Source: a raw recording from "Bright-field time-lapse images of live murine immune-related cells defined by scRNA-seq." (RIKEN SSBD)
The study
The depositors filmed single live mouse cells in bright field, isolated each with an automated cell picker and profiled it by single-cell RNA sequencing, which gave its type. One set covers three cell lines (T cell, leukemia, hematopoietic progenitor), the other primary blood cells (CD4+ T, CD8+ T and B cells).

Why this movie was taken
It is one of many single-cell recordings in a collection pairing label-free movies with sequencing-defined types, and was not chosen for any event. This cell was typed as the leukemia line; the lines were apparently imaged as a mixture (inferred from the file name). Nikon Ti2-E, 20x objective, one focal plane, 30 frames 1 min apart (0 to 29 min). There is no fluorescent marker: grey levels are optical contrast and depend on focus. The field is a 32 x 32 µm crop, enlarged from 100 to 400 px (0.08 µm per pixel), with fixed contrast. The crop appears re-centred on the cell in each frame (inferred), so travel cannot be measured and surrounding objects may shift. Any other cell in view is of unknown type. No treatment or control is recorded; medium, temperature and substrate are unknown.

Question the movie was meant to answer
No specific question is stated; what do the shape, outline and visible internal texture of this cell do over 29 min, if anything?

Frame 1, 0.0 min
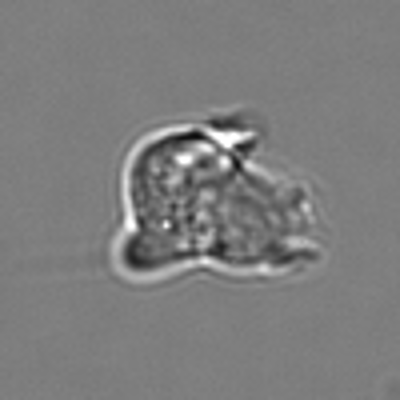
The system is a single mouse leukemia-line cell, a transformed blood cell whose shape depends on the balance between its actomyosin cortex, its attachment to the substrate and the pressure of its cytoplasm. In other leukocytes, actin polymerisation pushes out thin lamellae and ruffles, while cortical contraction can drive rounded, pressure-filled blebs and pull in the rear. With no label, contrast comes from refractive index and focus, so the movie can follow outline, protrusions and granules, but not actin or signalling. It tests whether this cell remodels over 29 min, before its RNA is read.

The cell is already far from a resting sphere: about 17 µm long and 13 µm across, it is irregular and asymmetric. One end is thick, with a strong bright rim and a smooth, granule-poor lobe set off by a notch, probably a bleb, blunt pseudopod or uropod-like rear. A very faint strand runs outward from this lobe, possibly a membrane tether or retraction fibre. The opposite end thins into a faint, uneven margin, consistent with a flattened lamella or ruffle, and a highly refractile flap rises from the flank between them, perhaps a membrane fold. Granules and vesicles crowd the thicker half; the smoother area beside them may hold the nucleus, though its boundary is unclear. This shape suggests a living, mechanically active cell, but one frame cannot show which end leads or whether it is moving.

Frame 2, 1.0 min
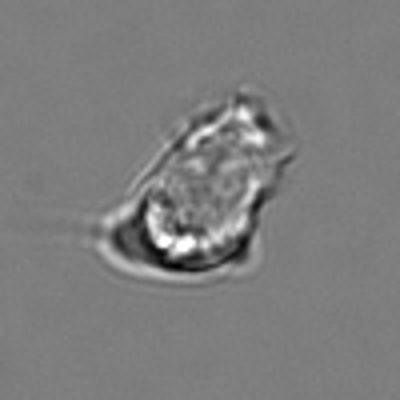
The cell remodels its whole outline within a minute, far too fast for growth and in the range of cortical contraction and actin-driven protrusion. Its domed, thick flank has become a nearly straight edge, the thin lobe on the opposite side is no longer extended there, and the body is narrower, about 12 µm across. Against the fixed background its centre also shifts about 6 µm, mostly toward the end that bears the strand, so the cell is translocating as well as reshaping.

The granule-poor zone, confined to one lobe before, now forms a broad crescent around that end, drawn to a point where the faint strand meets it. A highly refractile band marks its border with the granular body, probably packed vesicles plus a step in thickness. Organelles are excluded from actin-rich protrusions and from fresh blebs alike, so the crescent's nature is open. The opposite end is jagged and folded, perhaps ruffling or retracting. The strand was there at the start and stays with the same corner, which suits a tether; one step cannot show which end usually leads.

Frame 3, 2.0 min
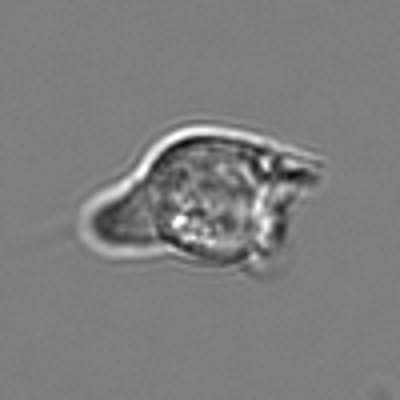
The cell gathers its broad granule-poor crescent into one blunt lobe about 5–6 µm long, while the granular body rounds up beside it. The lobe, a smooth convex flank and a folded opposite end now give the cell a clear long axis. Cortical tension probably rounds the body and squeezes fluid cytoplasm into the lobe, though actin polymerisation could also extend it.

A faint line crosses the base of the lobe where the granules stop. In other blebbing cells, old cortex can persist at a bleb's neck and hold organelles back, but a fold or a thickness step at the edge of the rounded body could look the same.

The refractile band bordering the crescent is gone, leaving a looser granule cluster, so vesicles have moved or shifted in focus. The opposite end bears a pointed projection and crumpled folds, either active ruffles or a retracting rear. The cell moves about 7 µm away from the strand side, back to almost where it began, with the strand still attached at the lobe tip. That is what a trailing tether would do, but after one step each way the front remains unresolved.

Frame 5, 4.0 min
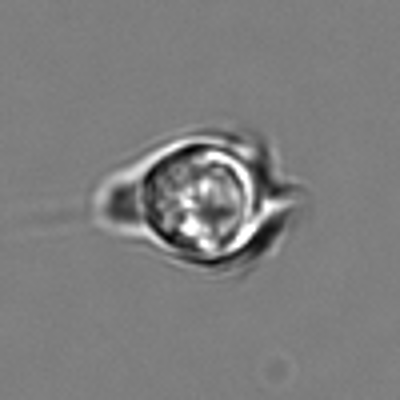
The cell shortens and rounds up over two minutes, from about 20 to 16 µm long, while advancing. By 3 min its crumpled end has opened into a broad, faint-edged fan, consistent with an actin-driven lamella, but the body does not widen and the whole footprint does not grow. By 4 min the fan has collapsed into folds and a short spike, and the granular body has rounded to about 9–10 µm, crowding its vesicles. The strong ring around the body suggests it has thickened, probably through actomyosin contraction or lost adhesion, though a focus shift could exaggerate this.

The opposite lobe behaves differently: it stays granule-poor and shortens from about 5–6 to 4 µm, with a sharp boundary at its neck. Such persistence argues against a brief bleb, which in other cells swells for 10–30 s and retracts within 1–2 min [PMC4632591]. The faint paired lines beyond its tip also persist. Against the fixed background the cell moves about 8 µm toward its fan and folds, and the lobe and strand follow. Migrating T cells likewise carry a lamellipodium in front and a uropod behind [PMC2808253], so a uropod-like rear trailing a membrane tether is now the better reading.

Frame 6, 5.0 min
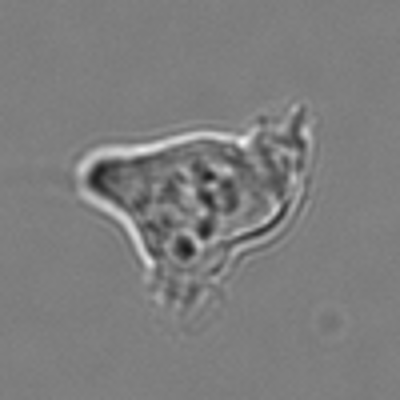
The cell re-spreads within a minute, reversing the contraction. The rounded body flattens into a roughly triangular sheet about 19 µm long, and two corners open into thin, finely ruffled margins, one at the formerly folded end and a new one on the lower flank. Actin polymerisation probably drives both, while the smooth, concave edge between the lobe and the lower ruffle suggests cortex under tension between attached corners. Spreading and rounding within a few minutes fit repeated protrusion and contraction.

The lobe persists as a thick, smooth corner, but the line at its neck has vanished and its cytoplasm now merges with the body. That line was therefore probably the edge of the rounded body, not a lasting cortical barrier. A faint strand still leaves the lobe tip, suiting a rear opposite ruffling fronts. Yet the cell slips about 6 µm back, partly toward the strand and partly toward the new ruffle, so its advance is not steady.

Flattening separates the vesicles, although their reversal from bright to dark mainly reflects focus. A round body about 2 µm across beside the lower ruffle could be a vacuole, macropinosome or lipid droplet.

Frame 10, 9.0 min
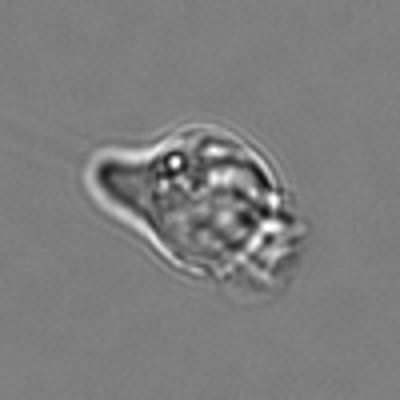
The cell now migrates while its ruffling side repeatedly rebuilds. From 5 to 6 min it shifts about 9 µm toward the newly opened lower ruffle, and by 9 min it has advanced a further 18 µm or so directly away from the smooth lobe. The lobe stays granule-poor and trails. Its strand swings by about 20° to lie behind the new heading. Opposite it, the two ruffling corners give way to one uneven margin by 6 min, then to a narrow spike plus a broad flap swelling along the lower flank at 7 min. By 8 min the body is a wide crescent, about 14 µm across, and by 9 min its margin has gathered into dense folds with a thin, faint-edged sheet beyond. Actin probably keeps pushing out lamellae that fold back or are pulled in by contraction.

This division of labour strengthens the uropod-like reading of the lobe. The strand trailing from its tip is clearer by 8–9 min, consistent with a retraction fibre, which other migrating cells leave at the trailing edge [PMC11081009], or with a membrane tether.

At 8–9 min a refractile round vesicle or droplet sits near the lobe's base, where granules also gather; whether it is the body seen at 5 min is uncertain, because position and focus both changed.

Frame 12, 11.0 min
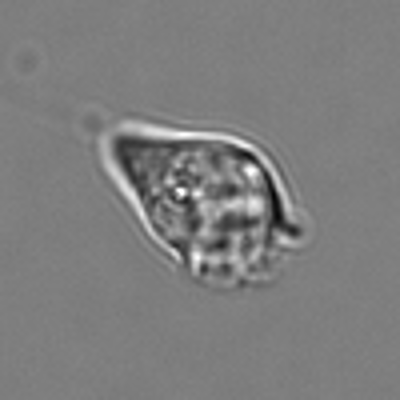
The cell goes through another spread-and-gather cycle while advancing about 13 µm away from its lobe, most of it in the second minute. At 10 min its body flattens and widens to about 14 µm, with fine, even texture and a broad, jagged ruffling margin opposite the necked lobe. By 11 min it has narrowed to about 11 µm, with the flanks drawn smooth and taut, the ruffles compacted and a stout finger left at one corner. Actin-driven spreading followed by actomyosin contraction probably explains this and carries the body forward. The body swings by roughly 25° around its rear, while the strand keeps nearly the same direction.

The lobe is less fixed in shape than before: by 11 min its neck has gone and fine granules reach nearer the tip of a tapered wedge, consistent with the body being drawn into it or the rear being pulled in. The strand is broadest at 10 min and still attached at 11 min, when a defocused round body sits on it at the lobe tip, possibly a membrane bead on a tether or debris. A second faint ring farther off is a fixed background spot, not part of the cell.

The refractile vesicle or droplet seems to stay near the lobe's base, its contrast flipping with focus.

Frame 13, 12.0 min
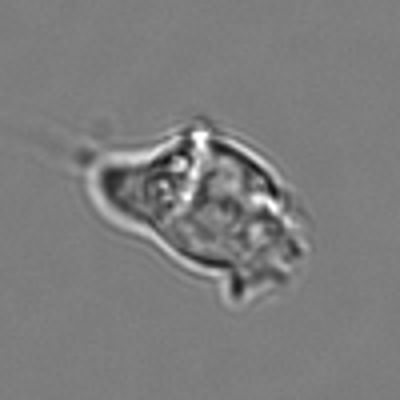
The cell slips back about 8 µm along the line of its strand as it re-forms its rear lobe: the tapered wedge becomes a blunt, smooth knob, both flanks curve inward at its base, and the body slims to about 10 µm while staying about 18 µm long. The front probably lost its hold, with an elastic tether or rear contraction pulling the cell back, though passive drift could contribute. The neckless shape at 11 min was a passing phase rather than the rear being absorbed.

A new refractile band about 7 µm long crosses much of the cell from an angular peak on one flank. Because the outline points outward there, a membrane ridge or fold under tension seems likelier than a constriction ring. Granules gather on its lobe side; the smoother zone ahead may be the nucleus, as in other crawling leukocytes, but no clear boundary confirms this.

The ruffling end swaps its finger for a stub on the opposite corner, with new folds between. A round body remains at the lobe tip, in line with the now clearer strand, and has moved with the cell, favouring a tether-associated bead over debris fixed to the substrate.

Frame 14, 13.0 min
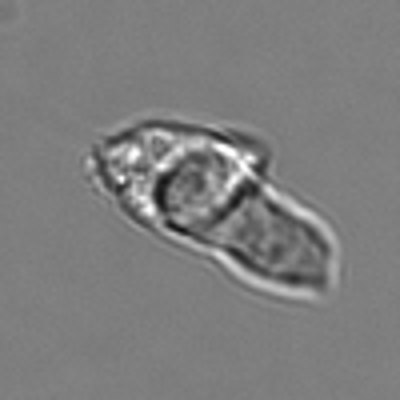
The cell surges about 13 µm forward within a minute while reorganising along its axis. The formerly ruffled end becomes a broad, smooth, granule-poor lobe about 9 µm long that points in the direction of travel, while granules and vesicles fill the opposite end, where the smooth knob had been. The cell lengthens to about 22 µm and narrows to about 8 µm, so contraction of the granular half probably drives fluid cytoplasm into a pressure-supported pseudopod, perhaps with actin polymerisation. The strand, now very faint, still leaves the granular end, so the contents shifted inside the cell; a whole-cell turn did not swap the ends.

Between them lies a round, finely textured body about 6–7 µm across, sharply bordered and nearly spanning the cell. It is probably the nucleus, which would support its earlier placement ahead of the granules, though a large vacuole is possible. Granules packed behind a nucleus match other crawling leukocytes, and the movement makes the new lobe the front.

A smooth, granule-poor lobe alone is therefore not a reliable uropod sign, since either end can take that form; the strand is the better marker of the rear. Only a small bead or fold remains at the granular tip.

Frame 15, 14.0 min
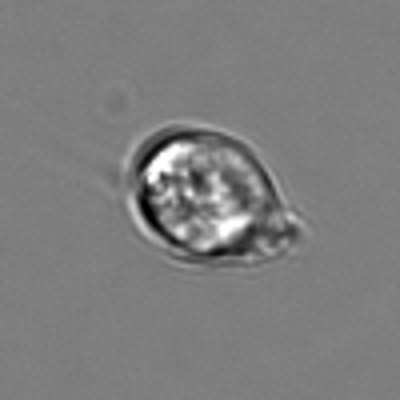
The cell contracts out of its elongated form and recoils about 13 µm toward its strand within a minute, shortening from about 22 to 16 µm while its body rounds to about 11 µm across. The smooth 9 µm lobe is reduced to a crumpled tip about 4 µm long. The front edge withdraws by roughly 16 µm and the rear also moves back, so the lobe was pulled in with the retreating cell, leaving folded surplus membrane; the body did not flow forward into it. Cortical contraction probably rounds the body, and poor adhesion at the front would let a stretched tether draw it back, which is a guess. The brief life of the lobe suits a pressure-driven, bleb-like pseudopod at least as well as a steadily growing actin front.

The round, probably nuclear body is no longer distinguishable. The thicker cell likely stacks granules over it, so this is not evidence that it changed. The granular end is now broad and domed, with a thin granule-poor rim that could be an incipient bleb or an edge effect.

Faint strands are clearer beyond this domed end, where the earlier knob lay. That fits a tethered rear that kept its place while the contents were reorganised.

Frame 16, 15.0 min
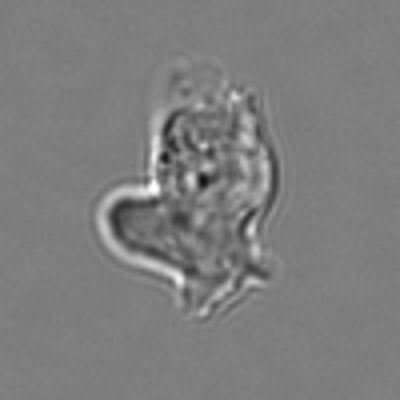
The cell re-spreads in several directions within a minute, undoing the contraction. It goes from a compact body about 16 by 11 µm to an irregular, lobed one about 21 by 14 µm, while slipping a further 6 µm or so back toward its strand. Its weaker internal contrast and separated granules fit a thinner, flatter cell, though focus may contribute.

Two kinds of protrusion coexist. On the strand side the rear lobe re-forms as a smooth, granule-poor bulge about 5 µm long and 7 µm wide at its base, with a strong rim suggesting a thick, rounded edge. Its sharp basal corners suggest cytoplasm pushed out between places where the cortex is held or folded. By contrast, one end spreads a faint, thin fan and the other an angular flap with a folded margin, both probably actin-driven lamellae.

Granules remain mostly in the half beside the fan, and no nuclear boundary is clear. The strand is very faint but still runs to the lobe, so the rear is kept while the ruffling front has split in two, competing to set the next heading.

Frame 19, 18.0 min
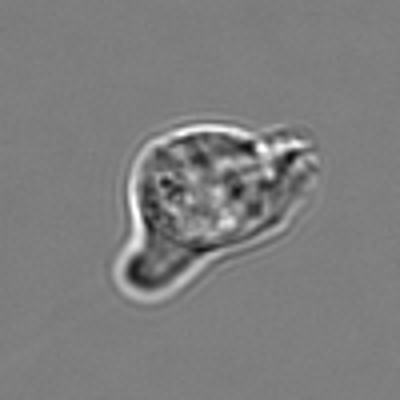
The cell turns and migrates as it gathers back into a single axis: over three minutes it travels about 28 µm, first toward the side where the fan had spread, roughly at right angles to its earlier advance. By 16 min the fan and angular flap have drawn in, leaving a triangular spike. At 17 min the body rounds up and stubby projections crowd one end, and by 18 min these compact into a folded tuft roughly opposite the lobe. The taut, strongly outlined body, now about 10–11 µm across, probably reflects renewed cortical contraction.

The broad lobe narrows into a knob about 5 µm wide rather than vanishing, which argues against a brief, simple bleb. Granules stay out of it, and a curved line again marks its base as the body rounds, supporting the reading of that line as the body's edge.

A very faint strand stays with the lobe tip throughout and is clearer from 17 min, when it has swung to lie behind the new heading. The lobe trails and the ruffles lead, as a uropod-like rear with a tether or retraction fibre would, so the axis survived the turn.

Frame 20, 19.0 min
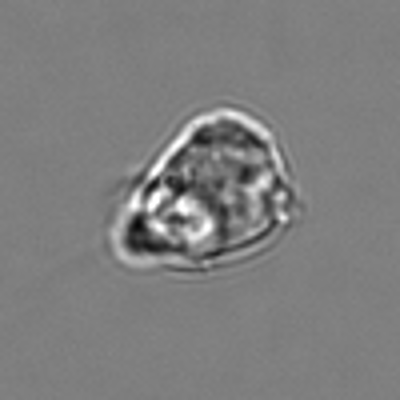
The cell contracts at both ends within a minute while advancing about 11 µm, going from about 19 µm long to a compact, three-cornered body about 16 by 12 µm. The folded tuft shrinks to a short, beaded margin, probably surplus membrane left as ruffles are pulled in. The necked lobe becomes a blunt, granule-poor corner only 2–3 µm deep, much like the wedge at 11 min. Its tip moves forward slightly farther than the leading margin, so the rear is being pulled up behind the body rather than the body backing into it.

Highly refractile vesicles or folds now form a curved cluster about 5 µm across at the lobe's base, consistent with organelles crowding there as the neck opens, although focus may exaggerate their brightness. The taut, angular flanks suggest that the cortex is held at corners rather than rounding freely. A faint flap on one flank could be a thin lamella or fold.

The faint strand still points to the lobe corner, so the tether, if it is one, outlasts the lobe's shortening. No nuclear boundary is clear.

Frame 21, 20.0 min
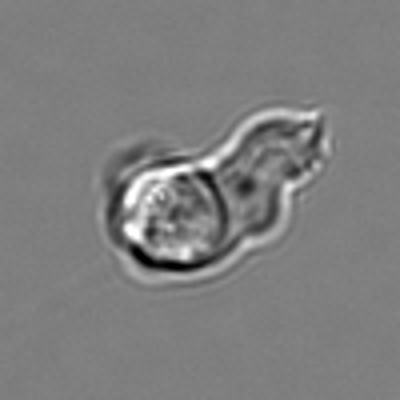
The cell splits into a rounded granular body and a long, paler extension within a minute, going from a compact 16 by 12 µm to about 20 µm long. The body tightens to about 9 µm with a very strong outline, so cortical contraction probably thickens it and drives fluid cytoplasm out through the formerly beaded, ruffling end. The extension is about 10 µm long and 7 µm wide at its base, with few granules, one prominent spot and a folded, beaded tip. Those folds suggest that ruffled membrane was carried forward, with actin possibly helping, rather than a smooth bleb inflating. The cell's centre moves only about 4 µm, so this minute is mostly elongation.

The granule-poor corner at the opposite end has gone, the body now filling that side, much as at 13 min. The strand is faint but still leaves this granular end, so contents have shifted from front to back within a cell that has not turned round. A sharp curve marks the body's edge toward the extension; whether the nucleus lies inside is unclear.

A faint flap beside the body may be a thin lamella out of focus.

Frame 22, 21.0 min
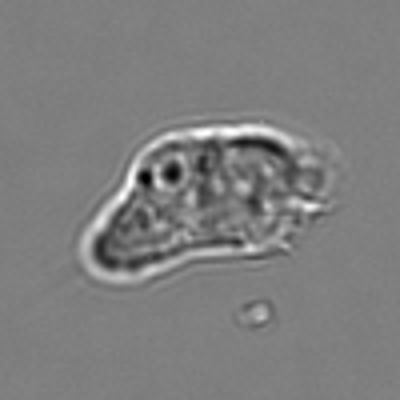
The cell releases its contraction and moves about 11 µm in the direction its pale extension pointed, within a minute: the rounded granular body relaxes and merges with the extension into one flatter wedge, still about 20 µm long. The sharp curve between them has vanished and vesicles are now spread through most of the cell, so that curve was again probably the edge of a thickened body, not a lasting barrier. The extension thus acted as a leading pseudopod into which contents advanced.

The end the granular body had filled draws out into a smooth, blunt lobe about 5 µm wide, while the opposite end keeps its ruffles as spikes, folds and a small, faint rounded flap. The lobe returns where the faint strand attaches, favouring a tethered rear that is stretched out as the body leaves. Fine texture reaches close to its tip, so it is less granule-poor than before.

Two round bodies, 1–1.5 µm across, stand out near the lobe's base, probably vesicles or lipid droplets brought into focus. A separate particle about 2 µm across lies off one flank; it may be debris or a shed fragment, but no shedding was seen.

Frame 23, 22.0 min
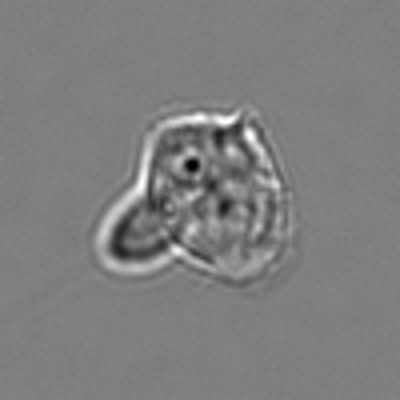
The cell advances about 8 µm behind a broadened front within a minute, shortening from about 20 µm to roughly 17 µm, with a granular body about 11 by 14 µm. Its tapered ruffling end opens into a wide, curved front: the spikes give way to a thin margin with folds running just inside it and one pointed corner. Actin-driven spreading probably builds this sheet, the inner folds being ruffles or surplus membrane.

Opposite, the blunt lobe becomes a knob about 5–6 µm across with a deep notch on one side. The fine texture that reached its tip has gone and granules stop at its base, so organelles probably moved back into the body as the neck tightened, although a thicker lobe would also blur them. Lines entering the base from both flanks leave a gap, fitting overlapping body edges rather than a closed barrier.

This repeats the broad-front, necked-lobe state of 10 min, again with the lobe trailing and a very faint strand beyond it, favouring a maintained polarity. One of the two droplets remains distinct. The separate particle is no longer where a fixed object would lie, consistent with loose, floating debris.

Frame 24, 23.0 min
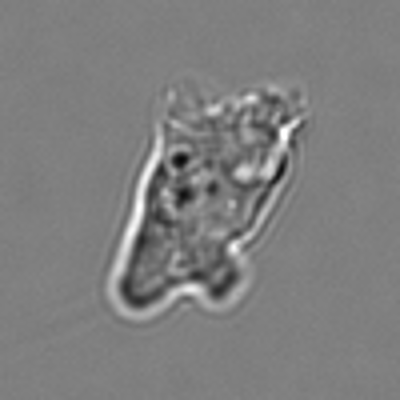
The cell stretches back into a long, tapered form within a minute, going from about 17 to 21–22 µm long while its middle narrows to about 10 µm and its footprint grows by about a fifth. Both flanks are drawn nearly straight, suggesting cortex held in tension between the two ends. The curved front becomes a crumpled, beaded margin about 11 µm wide, with a faint flap at one corner and a spike at the other. Its actin sheet has probably partly folded into ruffles, while the body spreads thinner lengthwise. The rear lobe swings about 9 µm round the cell as the centre moves only about 5 µm, so the axis turns and the advance pauses.

The knob loses its neck, and fine texture again extends toward its base. A second smooth lobe, about 4 µm wide, now bulges beside it, next to a refractile pinch. It may be a pressure-driven bleb at a weak or folded patch of cortex, or the body's pale lower corner rounding up. The strand is clearer and meets only the original lobe, so the tether, if real, marks one corner rather than the whole rear. The main droplet, if the same one, lies about 3 µm farther from that lobe's tip, consistent with contents moving forward or the rear stretching.

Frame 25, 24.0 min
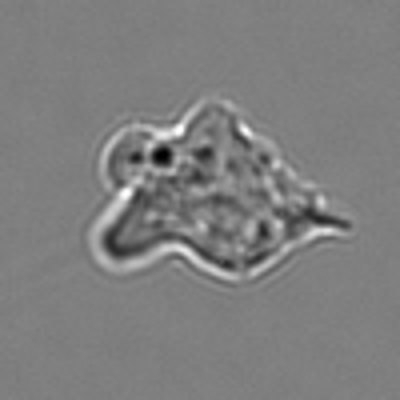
The cell breaks its taut, tapered form within a minute and bulges on several sides, widening to about 21 by 15 µm, and slips back about 7 µm toward its rear. On the flank that was nearly straight, a rounded lobe about 5 µm across swells out between two sharp, refractile corners, consistent with a pressure-driven bleb where the cortex yields or detaches. The main droplet, if the same one, sits at its neck, with a smaller dark granule inside. Cytoplasm has probably flowed in, carrying organelles, so this lobe is not strictly granule-poor. A blunter peak beside it could be another bulge or part of the former front.

The ruffling margin is drawn into a beaded edge ending in a spike about 3 µm long, probably a retracted or folded lamella; with the front pulled in, the backward slip may again be recoil. The second lobe seen at 23 min is gone, replaced by a broad convex flank containing granules; such brevity suits a bleb, though body flow could have absorbed it. The original smooth lobe persists, with the faint strand still in line. It moves back with the cell, so it is a lasting rear corner rather than a point fixed to the substrate.

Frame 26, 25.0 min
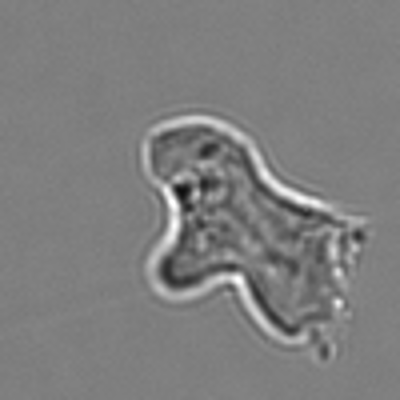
The cell reaches a very spread state, about 23 µm long with a footprint near 205 µm², about a third above its mean over the first 22 min, as it turns its local bulge into a broad lobe and re-opens its ruffling front. The rounded bulge of 24 min and the blunt peak beside it have merged into one smooth dome about 8 µm wide. One sharp corner at the old neck has gone and the other survives as a shallow indentation. Cytoplasm probably kept flowing in as the neck widened, so a short-lived bleb may have become a wider, pressure-supported pseudopod, although rotation of the body could also join them. The main droplet, if the same one, still sits just inside the indentation, and one dark granule lies deeper in the lobe.

At the far end, the spike gives way to a beaded, ruffled margin about 11 µm wide, probably a re-spread lamella with folded membrane. A small dark bead lies beyond one corner, perhaps on a retraction fibre.

The original lobe persists as a smaller, smooth knob, still aligned with the faint strand. Concave flanks on both sides of it suggest taut cortex between three corners. The cell shifts only about 3 µm, so protruding both ways at once brings little net advance.

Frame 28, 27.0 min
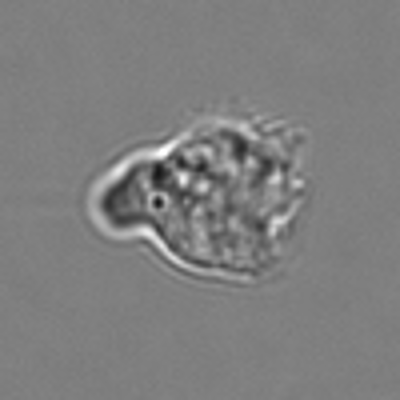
The cell shifts its ruffling activity around its edge, returns to one broad front opposite the strand-bearing lobe, and resumes migration, covering about 16 µm in two minutes. By 26 min the thick, smooth dome has become a thin, faint-edged, textured flap about 5 by 6 µm. The former ruffling margin turns smooth and taut, keeping only a small tuft at one corner. Actin has probably assembled a lamella where pressure first pushed the membrane out; other migrating cells can form blebs and lamellipodia together or switch between them [PMC3989058]. Fluid draining back and leaving crumpled membrane could look similar, so the pressure-supported pseudopod of 25 min was at most a brief stage.

By 27 min the cell shortens from about 23 to 17 µm, absorbing or folding in the flap. Its granular body widens to about 13 µm behind an arc of ruffles, repeating the layout of 10 and 22 min. In this minute the lobe tip moves only about 4 µm while the cell's centre shifts about 9 µm, partly because the flap is withdrawn.

The original lobe regains a neck and stays granule-poor, with faint paired strands still in line and turned toward the cell's new wake, which supports a tethered rear. A droplet about 1 µm across sits at its base; a second, distinct at 26 min, has become hard to identify, perhaps through focus.

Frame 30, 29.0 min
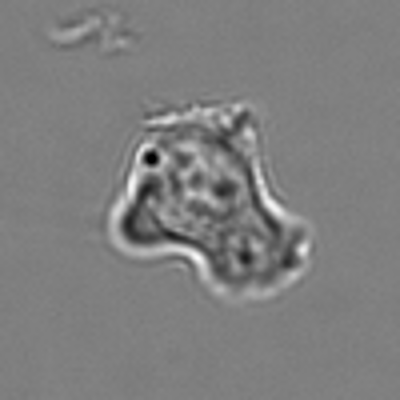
The cell splits its single broad front into two and then swaps how they protrude. By 28 min, while it hardly moves, one side has spread a thin, crumpled fan about 8 by 6 µm, probably an actin-driven lamella, while the other corner tapers to a spike. By 29 min the fan has collapsed into a ruffled strip about 9 µm long, the spike's corner has swollen into a thick, rounded lobe about 8 µm wide that holds granules, and the cell has moved about 10 µm toward that corner. Contraction around the body probably pushed cytoplasm there, although rotation or focus could exaggerate the swelling.

The rear lobe is dragged along but loses its neck on one side, with a faint strand still in line. The droplet, if the same one, moves from its base to the flank near the ruffles, so internal contents shift too.

The recording ends mid-cycle. Over 29 min the cell has travelled about 83 µm from its start, reshaping within single minutes around a recurrent, not permanent, smooth lobe. The structure newly in view lies about where the fan's faint outer edge had been, so a scrap of membrane left behind is possible, but drifting debris or a neighbour's edge fits too; no shedding was seen.

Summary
The cell is a single mouse leukemia-line cell that crawls while its cortex, adhesion and cytoplasmic pressure repeatedly reset its shape. Against the fixed optical background of the crop it ends about 83 µm from its start, usually moving several µm per minute. It stays irregular, active and undivided for 29 min. It spreads thin, ruffled margins (3, 5, 10, 15, 22, 28 min), probably by actin polymerisation, and gathers into thicker, compact forms (4, 14, 19 min), probably by actomyosin contraction. At 13 and 20 min the granular body fills the rear while a long, paler extension forms in front. At 24–26 min a rounded bulge broadens, then a thin flap appears in its place.

A smooth, granule-poor lobe keeps returning on one side, with a faint strand that stays on that side in every frame. The lobe and strand trail and the ruffles usually lead, so a uropod-like, tethered rear is well supported, though its molecular identity is not. Advance is uneven: the cell slips or recoils toward the strand at 4–5, 11–12, 13–15 and 23–24 min.

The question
This movie answers the descriptive question clearly for outline and partly for texture. The outline changes strongly within single minutes and often reverses (0–1, 3–5, 13–15, 19–22, 28–29 min), with length roughly 16–23 µm. The footprint averages about 154 µm² to 22 min and about 195 µm² at 23–26 min. The smooth lobe recurs (9, 15, 22, 29 min) but flattens, loses its neck or disappears (11, 13, 19, 20 min).

Granules mostly stay out of the lobe, yet fine texture enters it at 11 and 21 min. Round refractile bodies, perhaps droplets, shift between the lobe's base and the flank (9, 22, 29 min), but cannot be followed as one object. Their contrast reverses between 9 and 22 min, probably through focus, so brightness is unreliable. The nucleus is plausible only at 13 min.

Three T-cell-line cells in companion recordings stayed rounded and ended 1–8 µm from their start; two other leukemia-line cells carried a trailing knob and moved tens of µm. That is suggestive, but too few cells to call it leukemia-specific. Mechanism is not answered without markers, and some passive drift cannot be excluded.

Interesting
1. The lobe and strand (9, 22, 27 min) behave as a uropod with a retraction fibre or membrane tether: the cell moves away from them, and when its heading turns (5–9, 15–18, 25–27 min) the strand swings round behind. I am fairly confident of the polarity, less so of the identity. A membrane dye plus labelled ezrin and myosin would test it.

2. The cell surges about 13 µm at 12–13 min and recoils as far by 14 min, roughly along the strand's line. An elastic tether acting on a weakly attached cell could do this; flow or a small stage error could add to it. I am confident of the reversal, not the cause. Cutting the strand, or imaging adhesions, would separate these.

3. A bleb-like bulge becoming a thin flap (24–26 min) could mean that actin takes over where pressure first pushed the membrane out. My confidence is low to moderate, because drainage or rotation could look similar. Imaging F-actin and membrane every few seconds, with and without myosin or Arp2/3 inhibition, would separate these.

